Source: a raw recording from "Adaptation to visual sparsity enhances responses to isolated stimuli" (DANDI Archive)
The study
The authors image genetically targeted neurons of the motion-vision pathways in the optic lobe of living, head-fixed Drosophila watching light and dark patterns, and ask whether these neurons adapt to stimulus sparsity, that is, whether contrast changes are rare and isolated or dense.

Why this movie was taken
It is one of many recordings across several cell types, not chosen for what it shows, and may be uneventful. Mi1 neurons (medulla cells assigned to the ON, or brightening, pathway) express GCaMP6f (brighter = more calcium; genotype +;UASGC6f;R19F01) in a female aged 2-7 days. One optical plane. Top: fluorescence, fixed contrast. Bottom: difference from each pixel's median in this clip (grey none, white brighter, black dimmer). The clip is one minute from 2.2 min into a 7 min recording: 195 frames, 4 raw frames averaged in each, about 0.31 s apart at the stated 13 frames/s (the file also carries a conflicting rate of 3). Background subtracted, smoothed, enlarged 2x; no motion or bleaching correction added to the authors' alignment. Paired black and white edges may be tissue motion; faint stripes may be stray stimulus light. Stimulus identity and times are not recorded. No scale; orientation may be rotated or mirrored.

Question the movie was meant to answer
Does calcium in Mi1 neurons change during visual stimulation, and if so where, when and in which direction?

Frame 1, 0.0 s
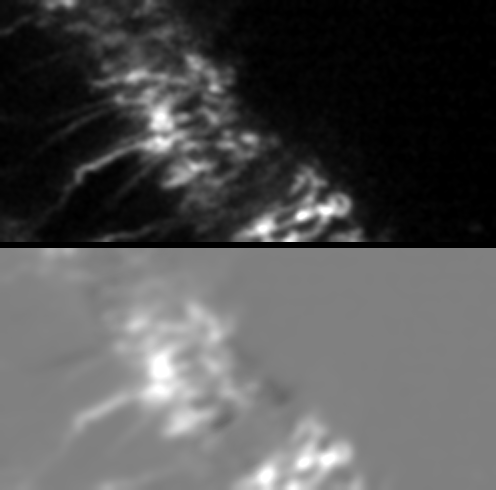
Mi1 neurons are columnar medulla cells, roughly one per visual column, so neighbouring arbors sample neighbouring points in visual space. From other work, photoreceptors drive L1, whose glutamate inhibits Mi1 through chloride channels containing GluClα. Light hyperpolarizes L1 and relieves that inhibition, so Mi1 depolarizes, calcium enters, and its cholinergic output excites T4 direction-selective cells. L1 is not the whole story: GABA acting on Rdl receptors also shapes the ON response, which survives when GluClα is removed from Mi1 alone (PMC6845231). Mi1 is thought to signal with graded voltage rather than conventional spikes, and GCaMP6f reports the resulting calcium with some lag. The experiment asks whether this ON response depends on how rare or dense contrast changes are.

The plane cuts a band of knotted neurites and varicosities, probably arbors in one or more medulla layers, with thin fibres leaving on one side; which layers and whether those fibres are axons or cell-body fibres cannot be settled here.

The clip opens with calcium already raised in two separate groups: the central arbors, strongest in two adjacent swellings and extending to the arbors just above and just below them, and a lower cluster of beaded processes. Both stand well above their clip median, as does the kinked fibre joining the central group, so the elevation spans connected neurite as well as terminals. The uppermost arbors and most of those between the groups stay near baseline, and a few small spots sit below it. This local pattern fits a few columns seeing brightening, but the stimulus is unknown.

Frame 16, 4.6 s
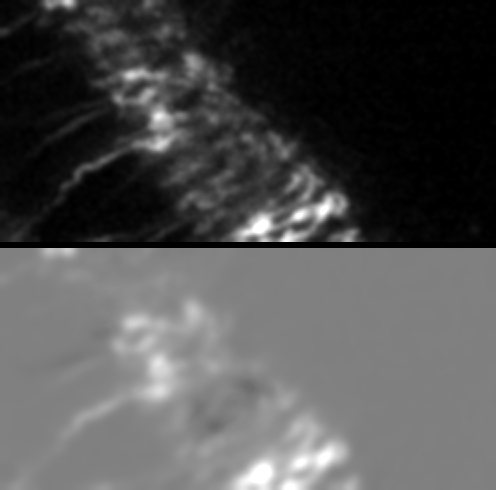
Calcium in the Mi1 arbors changes locally, with neighbours following different time courses, as expected if each column follows the light at its own point in visual space. In the central group the arbors just below the two bright swellings decline over the first 1.5 s, partly recover by about 2.5 s, then fall again, several ending below their clip median. The swellings dip by about a quarter to a third near 1.8 to 2.2 s, rebound at 2.5 s, hold, and decline from about 4 s; they and their kinked fibre weaken but remain elevated. The upper arbors dip early, then rise twice, peaking at 2.8 and about 3.9 s. By 4.6 s only the uppermost are near baseline, while those just above the swellings stay raised. In the lower beaded cluster most processes stay high throughout, but the lowest bead surges to a peak near 1.8 s and loses two thirds of it by 4.6 s.

The arbors hold their positions while brightness changes, so tissue motion is a poor explanation. Falling calcium would fit L1 depolarizing in darkness and restoring inhibition of Mi1, with calcium clearance and GCaMP6f decay slowing the visible drop. The lower cluster's steadiness could reflect steady light, repeated brightening too fast to resolve, or slow calcium clearance, and its core is too bright for the display to show small changes; without stimulus times, adaptation cannot be judged.

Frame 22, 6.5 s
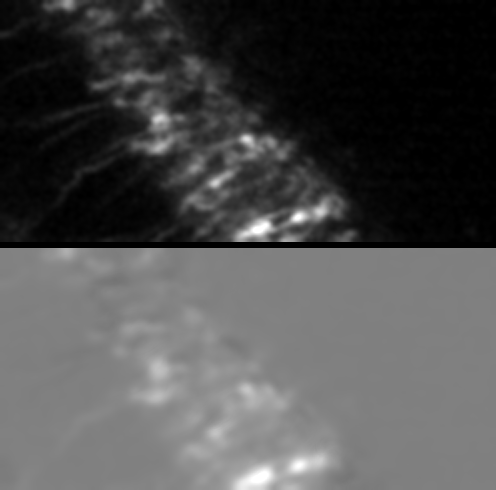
Mi1 arbors below the two central swellings reverse direction: parts of them still below their clip median at 5.8 s, they climb above it by 6.5 s. The rise is quick, and beads at the band's outer margin brighten together with elongated processes deeper in, as expected if light relieves L1's glutamatergic inhibition in one or a few columns whose arbors span this depth. Shared wiring is a guess, since single cells cannot be traced.

The upper arbors respond earlier, rising between about 5.2 and 5.8 s and falling back as the lower ones climb; the arbors just above the swellings brighten with them. This could be a bright feature crossing visual space or independent flicker at separate points; one sequence cannot tell. The swellings stay elevated while their kinked fibre loses most of its signal, so calcium is not uniform along the connected neurite. The lower cluster stays high in its core, but its looped outer processes decline.

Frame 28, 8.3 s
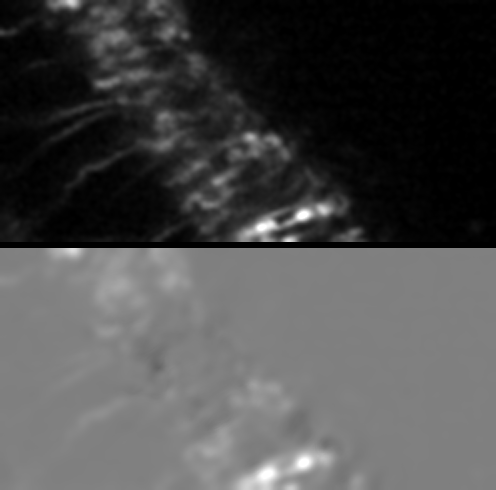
Mi1 calcium keeps changing arbor by arbor. The two central swellings, raised since the clip began, lose much of their excess by about 7.1 s, hold roughly steady, then drop close to their clip median by 8.3 s. Renewed L1 inhibition or a waning response to unchanged light would both fit.

The arbors below them fade by 7.1 s and peak again near 8.0 s, before weakening once more. Repeated brightening is a likely cause, with GCaMP6f smoothing each rise and fall. The uppermost arbors dip by 7.1 s, rise abruptly by 7.4 s and stay raised. Since upper and lower arbors are now high together at 8.0 s, a single bright feature sweeping across them looks less likely than separate or shared flicker.

The lower cluster's core remains high. Tissue has shifted slightly by 8.3 s and looks sharper, so the dark spot beside the swellings and the clearer fibres may partly reflect movement, but the broader arbor changes began earlier.

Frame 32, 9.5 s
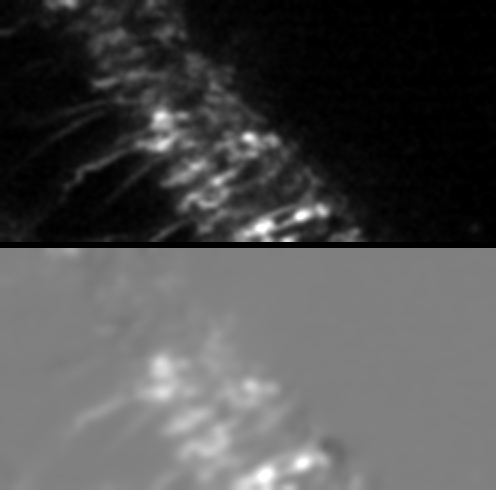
Mi1 calcium now rises through the central and lower-central arbors while the uppermost ones later fall. The two central swellings, near their clip median at 8.3 s, recover by 8.6 s, are clearly raised by 8.9 s and remain strong at 9.5 s. Their kinked fibre brightens with them, so calcium is again elevated along neurite and varicosities together. This rebound favours varying synaptic drive, perhaps renewed release from L1 inhibition, over a response that simply waned for good under unchanged light.

Below the swellings, the outer beads rise early, by 8.6 s, whereas the elongated processes deeper in dip at about 9.2 s and are strongest at 9.5 s. Different columns, or different layers of the same cells, could explain this.

The uppermost arbors stay raised through 9.2 s, then drop nearly to median within one frame, fast enough to suggest abrupt loss of drive, though slight focal movement may add to it. Since the central arbors do not dim with them, the control looks local. The lower cluster's core stays high.

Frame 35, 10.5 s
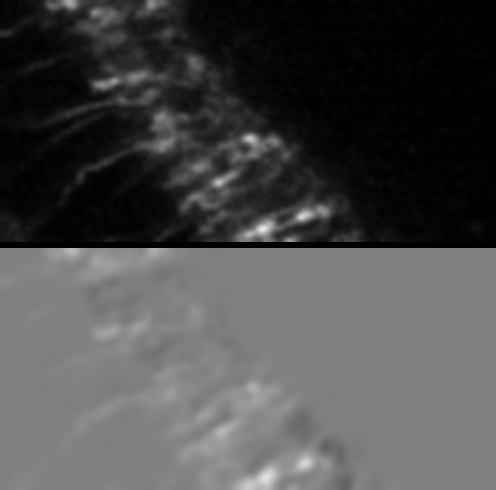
Mi1 calcium now ebbs from the central arbors downward, while arbors toward the upper end of the band first fall, then partly recover. The two central swellings lose signal in successive steps from 9.5 to 10.5 s, the upper one reaching its median and the lower one staying slightly above. The looped processes below them hold through 9.8 s before fading, and the outer beads, after easing by 9.8 s, fade to a similar degree. A gradual decline could mean L1's inhibition returning at different times in different columns, with calcium clearance and GCaMP6f decay stretching each fall.

The uppermost arbors go below median at 9.8 to 10.2 s, so their abrupt loss at 9.5 s continued. By 10.5 s some of them brighten, as do elongated processes between them and the swellings, while neighbours stay dim. This may be renewed drive to a few columns, but the upper fibres also sharpen, so movement could contribute. The kinked fibre remains visibly raised as its swellings fade, although it has lost about half its 9.5 s excess. The lower cluster's core, high since the clip began, loses nearly half of its excess within this second, and its ring-like outer arbor drops below median. Some drive to those columns has probably ended, though a small change in the plane could add to the loss.

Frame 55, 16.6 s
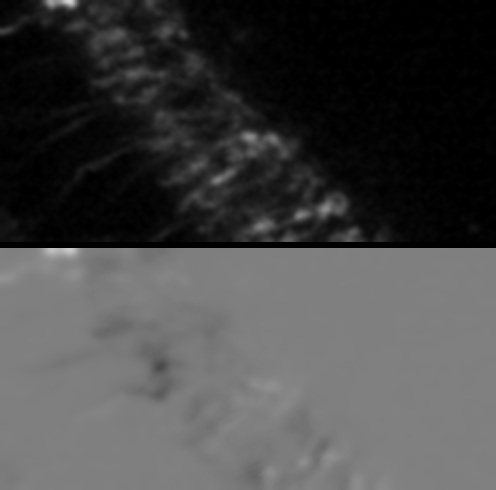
The Mi1 arbors in the lower cluster go on losing the calcium they held at the start: the core, already reduced, recovers partly to a small peak at 11.4 s, is lower by 12.6 s, only modestly raised by 13.5 s and near or below median by 16.6 s. The stimulus there may have ended, or the response may have adapted. A third cause is visible: over the same seconds the fibres and bead outlines change shape along the whole band, so the plane is probably sliding to a slightly different depth and carrying some bright processes out of view.

Calcium still changes locally on top of this. The looped central arbors dim by 11.4 s, peak at 12.6 and again at 14.5 s with a dip between, and then decline. The two swellings just above fall below median by 11.4 s, approach it near 15 s and drop again, so neighbours remain independently driven, probably by separate columns. The lowest beads brighten at 12 to 12.6 s and again near 15 s, while the core fades. The kinked fibre stays raised at 11.4 s while its swellings are low, but it thins out by 12.3 s as the plane shifts, so whether fibre and swellings belong to one cell remains open.

Upper elongated processes are raised at 11.4 and 13.5 s, then below median by 16.6 s, when the topmost varicosities are bright.

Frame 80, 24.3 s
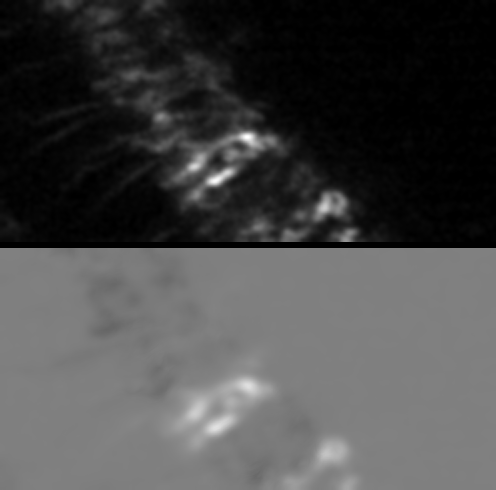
Mi1 calcium surges in the looped central arbors, the strongest response of this interval. After lying near or below median at 17.8 and 19.1 s, these arbors rise weakly at about 20.6 and again at 22.5 to 22.8 s. They then brighten sharply, with most of the rise falling in a single frame between 23.7 and 24.0 s, and are still climbing at 24.3 s. Outer-margin beads and deeper elongated processes rise together, a column-like pattern that fits brightening at one or a few neighbouring points releasing Mi1 from inhibition. Their shape is preserved, so movement alone is a poor explanation.

Activity before this is weaker and scattered: upper elongated processes rise at 19.1 to 19.4 s, the topmost arbors at 20.3 s, and outer beads just above the lower cluster at 22.8 to 23.1 s. A stronger brief response reaches the elongated processes above the swellings at 20.9 s and the two swellings at 21.2 s. The swellings jump from well below median to slightly above it within one frame and fall back by 22.2 s; the tissue moves slightly at 21.5 s, but the elongated processes had begun to rise before that. The swellings also climb close to median at 24.3 s as the loop surges.

By 24.3 s the ring-like arbor of the lower cluster is raised again, separated from the loop by low-calcium arbors, as if separate columns were stimulated. The cluster's core stays near or below median, so only part of it has recovered.

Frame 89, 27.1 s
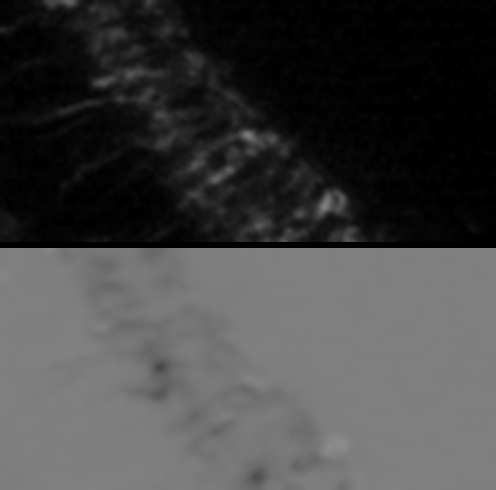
Calcium in the looped central Mi1 arbors falls from its 24.3 s peak in two stages: quickly until about 25.2 s, then little change through 26.5 s before most processes reach median or below by 27.1 s. The deeper processes lose more of their excess at first than the outer beads. The pause is longer than simple GCaMP6f decay would predict, so some excitatory drive, or weaker inhibition, probably persisted.

The swellings above the loop flicker instead: both rise briefly at 24.6 s, the upper one more, both rise again at 25.8 s together with the upper arbors, and they drop well below median by 27.1 s. The shared 25.8 s rise is gone by 26.2 s, so it could be a brief brightening over several columns, though slight movement may contribute.

The lower ring-like arbor follows its own course. It keeps climbing while the loop falls, peaks at 24.9 s, drops to about a third by 25.5 s, rises again at 26.2 s and is near median by 27.1 s, with only part of its rim still raised. Two peaks about 1.2 s apart look like repeated drive to its column rather than one slow decay. The plane may also move a little as the band dims at 27.1 s, so focus could add to that final widespread fall.

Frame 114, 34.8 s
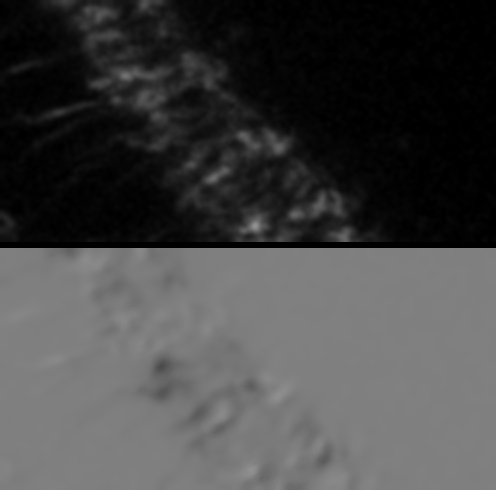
Mi1 calcium rises in separate transients in the lower arbors, with an upper response between them. At 27.7 to 28.3 s a deep varicosity in the lower cluster and beads at the outer margin are raised, together with a few deep central processes. By 29.5 s most have fallen to median or below, while the topmost arbors begin to surge; they peak at about 30.2 s, and the elongated processes just beneath, low at first, follow at 30.5 s before all fade by 31.1 s. Meanwhile the looped central arbors sink well below median. This alternation fits brightening at different points in visual space, with inhibition of Mi1 lifting column by column.

At 32.3 to 32.6 s the deep varicosity responds again, more strongly, now with a neighbouring beaded process and a bead at the central outer margin. The varicosity and beaded process dip by 33.2 s, show a smaller rise at 33.5 to 34.2 s and are near median by 34.8 s. Repeated responses in the same varicosity with different partners suggest separate columns under changing light. The tissue also shifts briefly at 32.3 s: the string of beads seen early in the clip reappears and the ring-like arbor loses its outline, so part of this response may be a change of plane.

The ring-like arbor is only weakly raised, near 27.7 and 29.8 s, and otherwise lies near or below median. The two swellings stay low throughout, so they probably lack drive, though slow drift out of plane is possible. Slight movement likely explains the paired edges at 34.8 s.

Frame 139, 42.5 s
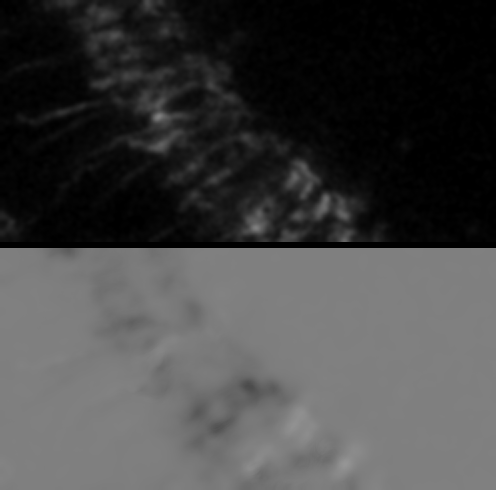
Mi1 calcium sinks to its lowest level so far, then returns to the two central swellings. From about 35 to 39 s nearly every arbor lies below its clip median, and fluorescence across the band falls to roughly 30% of its opening level. Little ON drive, or stronger inhibition, would fit; from other work, Mi1 calcium drops below rest when L1 is activated (PMC6079023), but lost focus or some bleaching could also lower the whole band. The exception is at the lower outer margin, where the lowest bead and the rim of the ring-like arbor rise at 36.0 s, fade by 37.2 s and rise weakly again at 37.5 s. The deep varicosity stays well below median.

Recovery comes in pieces. The topmost arbors and a departing fibre brighten at 39.1 s, the looped central arbors at 39.7 s, and the swellings at 40.0 s, when the fibre and lower outer beads are also raised. The loop falls below median by 40.3 s and stays there, while the swellings dip briefly and then hold a rise from 40.6 to 41.5 s, so drive probably ended sooner in the loop's columns. The sharper fibres suggest focus contributes, but it would hardly split neighbours this way.

By 42.5 s the swellings are near median and upper arbors below it, while the deep varicosity climbs back towards median and outer beads rise. The swellings' return weakens my suggestion that they had drifted out of plane and shows that they can still respond.

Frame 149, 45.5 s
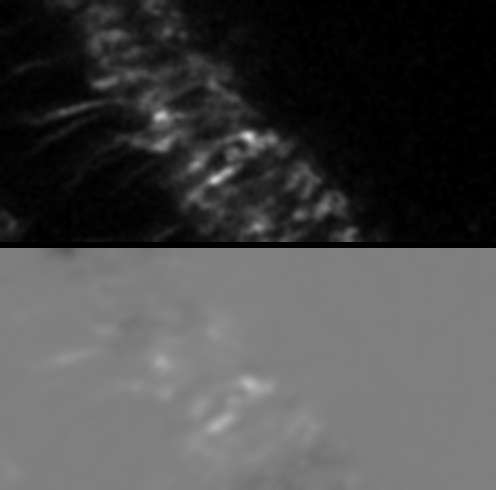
Calcium peaks shift between neighbouring groups of Mi1 arbors, and the looped central arbors respond twice. From below median at 42.5 s, the loop's deep processes rise by 43.1 s, together with the ring-like lower arbor, while the two swellings dip. The loop fades first. The ring-like arbor stays high at 43.4 s and falls below median by 44.0 s, as the swellings rise towards their 44.6 s peak. Upper arbors brighten by 44.9 s, then the loop surges again at 45.5 s, its outer bead and deeper processes together.

This order resembles drive passing upward through the columns, but the loop's return fits independent local flicker equally well. Each rise probably reflects brightening that lifts L1 inhibition. The loop's second response, at least as strong as the first some 2.4 s earlier, gives no sign of fatigue, although unequal stimuli could hide adaptation. Fibres sharpen at 43.4, 44.9 and 45.5 s, so focus may contribute to the later rises, but it explains the opposed changes poorly.

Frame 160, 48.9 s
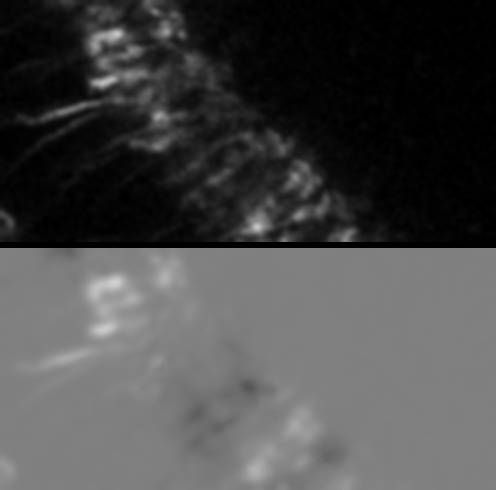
Mi1 calcium moves out of the looped central arbors and ends high at the upper end of the imaged band, just after a peak at the lower end, probably because inhibition lifts in some columns as it returns in others. The loop is highest at 45.8 s and stays raised at 46.2 s, along with more of its outer beads and the ring-like lower arbor, but is near median by 46.8 s and clearly below by 48.3 s.

The two swellings and upper arbors then partly alternate: the swellings peak at 47.4 s, the upper arbors at 47.7 s, the swellings again at 48.3 s, and the upper arbors surge by 48.9 s as the swellings fade. This back-and-forth favours local flicker over one feature crossing the columns.

The deep varicosity, below median until 47.1 s, climbs with nearby outer beads to a joint peak at 48.6 s. Both have lost about half their excess by 48.9 s, when the upper arbors surge and the ring-like arbor falls below median. A departing fibre strengthens with the upper arbors at 47.7 and 48.9 s, but it also sharpens, so focus may contribute to both. Focus explains the varicosity's rise less well, because the loop between these groups moves the opposite way.

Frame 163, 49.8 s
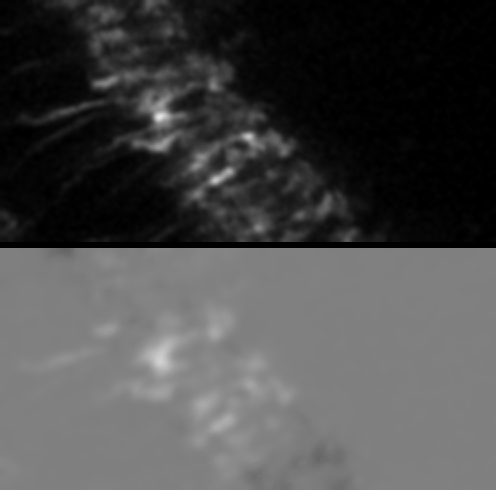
Mi1 calcium moves from both ends of the band into its centre, probably because L1 inhibition returns in the outer columns while lifting in the central ones. The upper arbors lose most of their excess between 48.9 and 49.5 s, as the two swellings rise by 49.2 s, peak at 49.5 s and begin to ease. Beads across the band from the swellings, at its outer margin, rise with them, a column-like pattern that could be different layers of the same cells.

The looped arbors follow abruptly: still below median at 49.5 s, their deep processes and outer beads are raised by 49.8 s. Rapid Mi1 depolarization and calcium entry would explain such an onset. The deep varicosity and nearby outer beads meanwhile fade gradually, as slower clearance and GCaMP6f decay would predict.

This order runs downward, opposite to that at 43–45 s, so no fixed spread through the arbors is evident; moving features or local flicker both remain possible. Fibres sharpen at 49.8 s, so focus may exaggerate the loop's jump.

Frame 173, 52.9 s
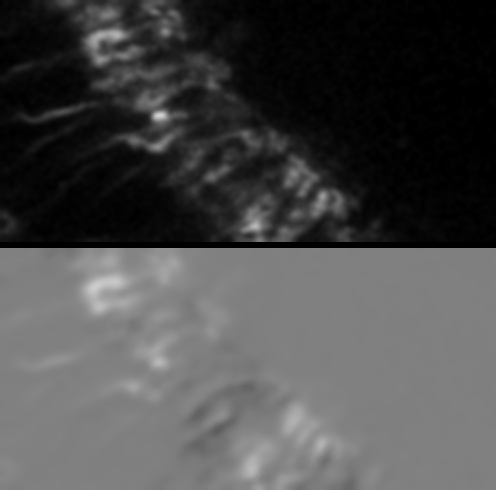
Calcium in the lower Mi1 arbors rises in a brief two-step sequence, while the centre and upper end respond on their own schedules. The deep varicosity and the outer beads across the band from it, near or below median at 50.5 s, jump up together by 50.8 s. By 51.4 s the varicosity has largely subsided and the ring-like arbor and lowest bead peak instead, then weaken by 52.0 s. The handover fits light lifting inhibition in adjacent columns in turn. The varicosity has a weaker second rise near 51.7 s, and it and the outer beads rise together again by 52.9 s; this recurring pairing, also seen near 48.6 s, suggests two layers of one column.

The swellings flicker: they fade at 50.8 s, recover by 51.1 s, weaken again by 51.7 s, then surge at 52.0 to 52.3 s and ease. The upper arbors rise modestly at 50.5–50.8 s, return to about median, then surge within one frame at 52.3 s, their second response being the stronger, with no sign of fatigue. The loop drops to near median by 50.5 s, responds briefly at 51.1 and 51.7 s and ends below median, though its paired edges suggest slight movement contributes to the last change.

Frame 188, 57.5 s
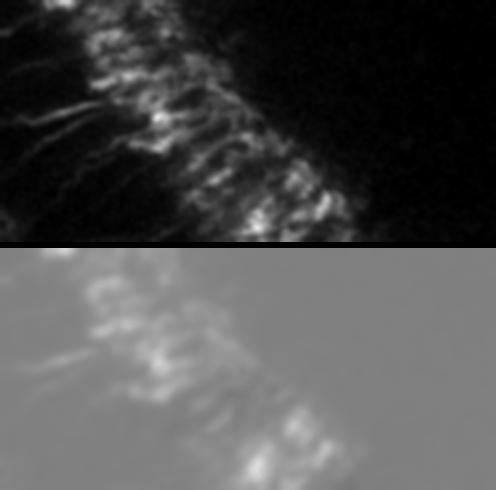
Mi1 calcium rises in repeated rounds at both ends of the imaged band, interrupted by a separate response in the centre. The upper arbors, already raised, peak at 53.5 s, decline through 54.5 s and are only slightly raised by 55.1 s. A smaller peak follows at 55.7 s, and by 56.6 s they surge again to a level somewhat below the first. That drop is too small to call fatigue, since unequal stimuli could produce it. Arbors across the band rise and fall in step with them, probably a second layer of the same column or columns.

The looped central arbors brighten at 53.5 s and, more strongly, at 54.8 to 55.1 s, when deep processes and outer beads rise together within one frame while the upper arbors fall. They are back near or below median by 55.7 s. This opposed timing again fits inhibition lifting in separate columns at different moments.

The deep varicosity peaks at 55.4 s and, more strongly, at 56.6 s. Outer beads join it each time, supporting the column-like pairing suggested earlier, although more of the lower beads, and the ring-like arbor, respond in the first round. By 57.5 s the upper arbors have eased while the swellings and the arbors around them rise, and the topmost varicosities are still bright after peaking at 56.9 s. Fibres look sharper by then, so focus may add to this broad rise, but the loop's weak response at 57.5 s argues against focus alone.

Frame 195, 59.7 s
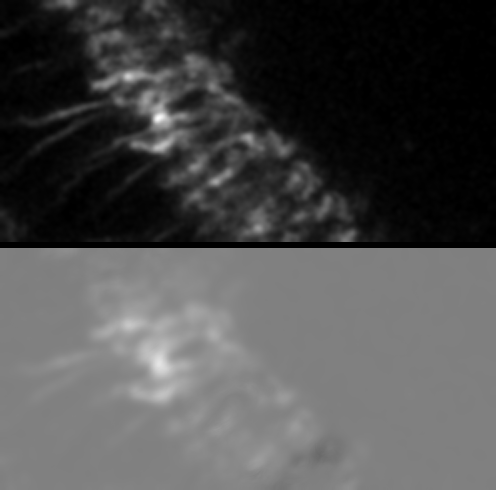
Mi1 calcium concentrates in the central columns as both ends of the band fade, probably because inhibition returns at the ends while the centre remains released from it. In the lower cluster the deep varicosity responds twice, at 57.8 s and almost as strongly at 58.8 s, before falling nearly to median by 59.7 s. The ring-like outer arbor peaks at 58.2 s, between those two responses, and drops below median by 59.4 s, so it at least follows its own course, perhaps in a neighbouring column. The uppermost arbors lose most of their excess between 58.5 and 59.1 s.

The two swellings stay raised throughout and strengthen by 59.4 s to their highest level since the first seconds of the clip, when the elongated processes just above them peak and arbors across the band rise too. A raised level lasting about 2 s suggests continuing drive rather than GCaMP6f decay alone. The looped arbors also respond clearly, peaking at 58.8 to 59.1 s at a level like their 54.8 s response, then ease.

The plane shifts slightly over these last seconds, but focus poorly explains changes of opposite sign in neighbours. Over the minute, Mi1 calcium rises and falls locally and repeatedly; without stimulus times, adaptation remains untested.

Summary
Mi1 neurons relay brightening, one cell per visual column. From other work, light hyperpolarizes L1, lifts its glutamatergic inhibition of Mi1 and lets Mi1 excite T4, with GABAergic inhibition also contributing (PMC6845231). Here calcium rose and fell in small groups of arbors, each on its own schedule. The lower cluster's core held high calcium until about 9.5 s, lost nearly half by 10.5 s and was near median by 16.6 s; its looped outer processes fell earlier. The two central swellings started high, faded by 8.3 s, rebounded by 9.5 s, stayed mostly low from about 11 to 39 s apart from brief rises, and responded again from 40 s. The looped central arbors surged at 24.3 s and repeatedly from 40 s, including 54.8 and 59 s. Fluorescence across the band sank to about 30% of its opening level near 36 s, then recovered to roughly three quarters. After 43 s, brief peaks alternated among the upper arbors, centre and lower varicosities, and at 59.7 s the centre was highest. Light acting on separate columns is the likely driver, but the order of activation was not fixed, so no single moving feature is established. The plane drifted between about 10 and 28 s, so comparisons of early with late levels are less secure than brief local changes.

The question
Partly. Mi1 calcium clearly changes, in both directions: local rises, falls back and dips below the clip median. The lower cluster and central swellings are high at 0.0 and 9.5 s, nearly all arbors are low at 36 s, the upper arbors and deep varicosity are raised while the loop is low at 48.9 s, and the centre is raised at 59.7 s. Opposed changes in neighbours within one plane are poorly explained by movement, though focal shifts probably alter some amplitudes. Without stimulus times, I cannot show that light caused any rise, call a response ON or OFF, or judge adaptation to sparsity. Dips below median need not be active inhibition, although L1 activation does lower Mi1 calcium (PMC6079023).

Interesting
1. The deep varicosity and outer beads across the band repeatedly rose together (48.6, 50.8, 52.9, 55.4, 56.6 s), usually within one 0.3 s frame, while barely following the loop between the two ends. They may be two layers of one column. Moderately sure, since the lowest beads diverged. Single-cell labelling with local flashes would test it.

2. The lower cluster stayed high for about 9.5 s, whereas later responses were mostly brief. In other work Mi1 calcium during a 5 s light step peaks and decays to a plateau within 2 s (PMC6845231). Sustained drive, slow clearance or a changed stimulus could explain this; drift of the plane probably adds to the loss, and the core was too bright for the display to show how flat it was. The loss of signal is sure, its cause unknown. Steady and flickering light with volumetric imaging, plus voltage imaging, would separate these.

3. The kinked fibre and adjoining swellings dissociated: the fibre had lost more than the swellings by 6.5 s, yet remained visible at 10.5-11.4 s as they faded. Near 59 s the lower swelling was about as bright as at 9.8 s but the fibre had only a third of its signal, so it had probably left the plane, or belongs to a different cell. Separate calcium handling is possible but has low confidence. Sparse labelling with a calcium-insensitive marker would identify the cell and control for focus.

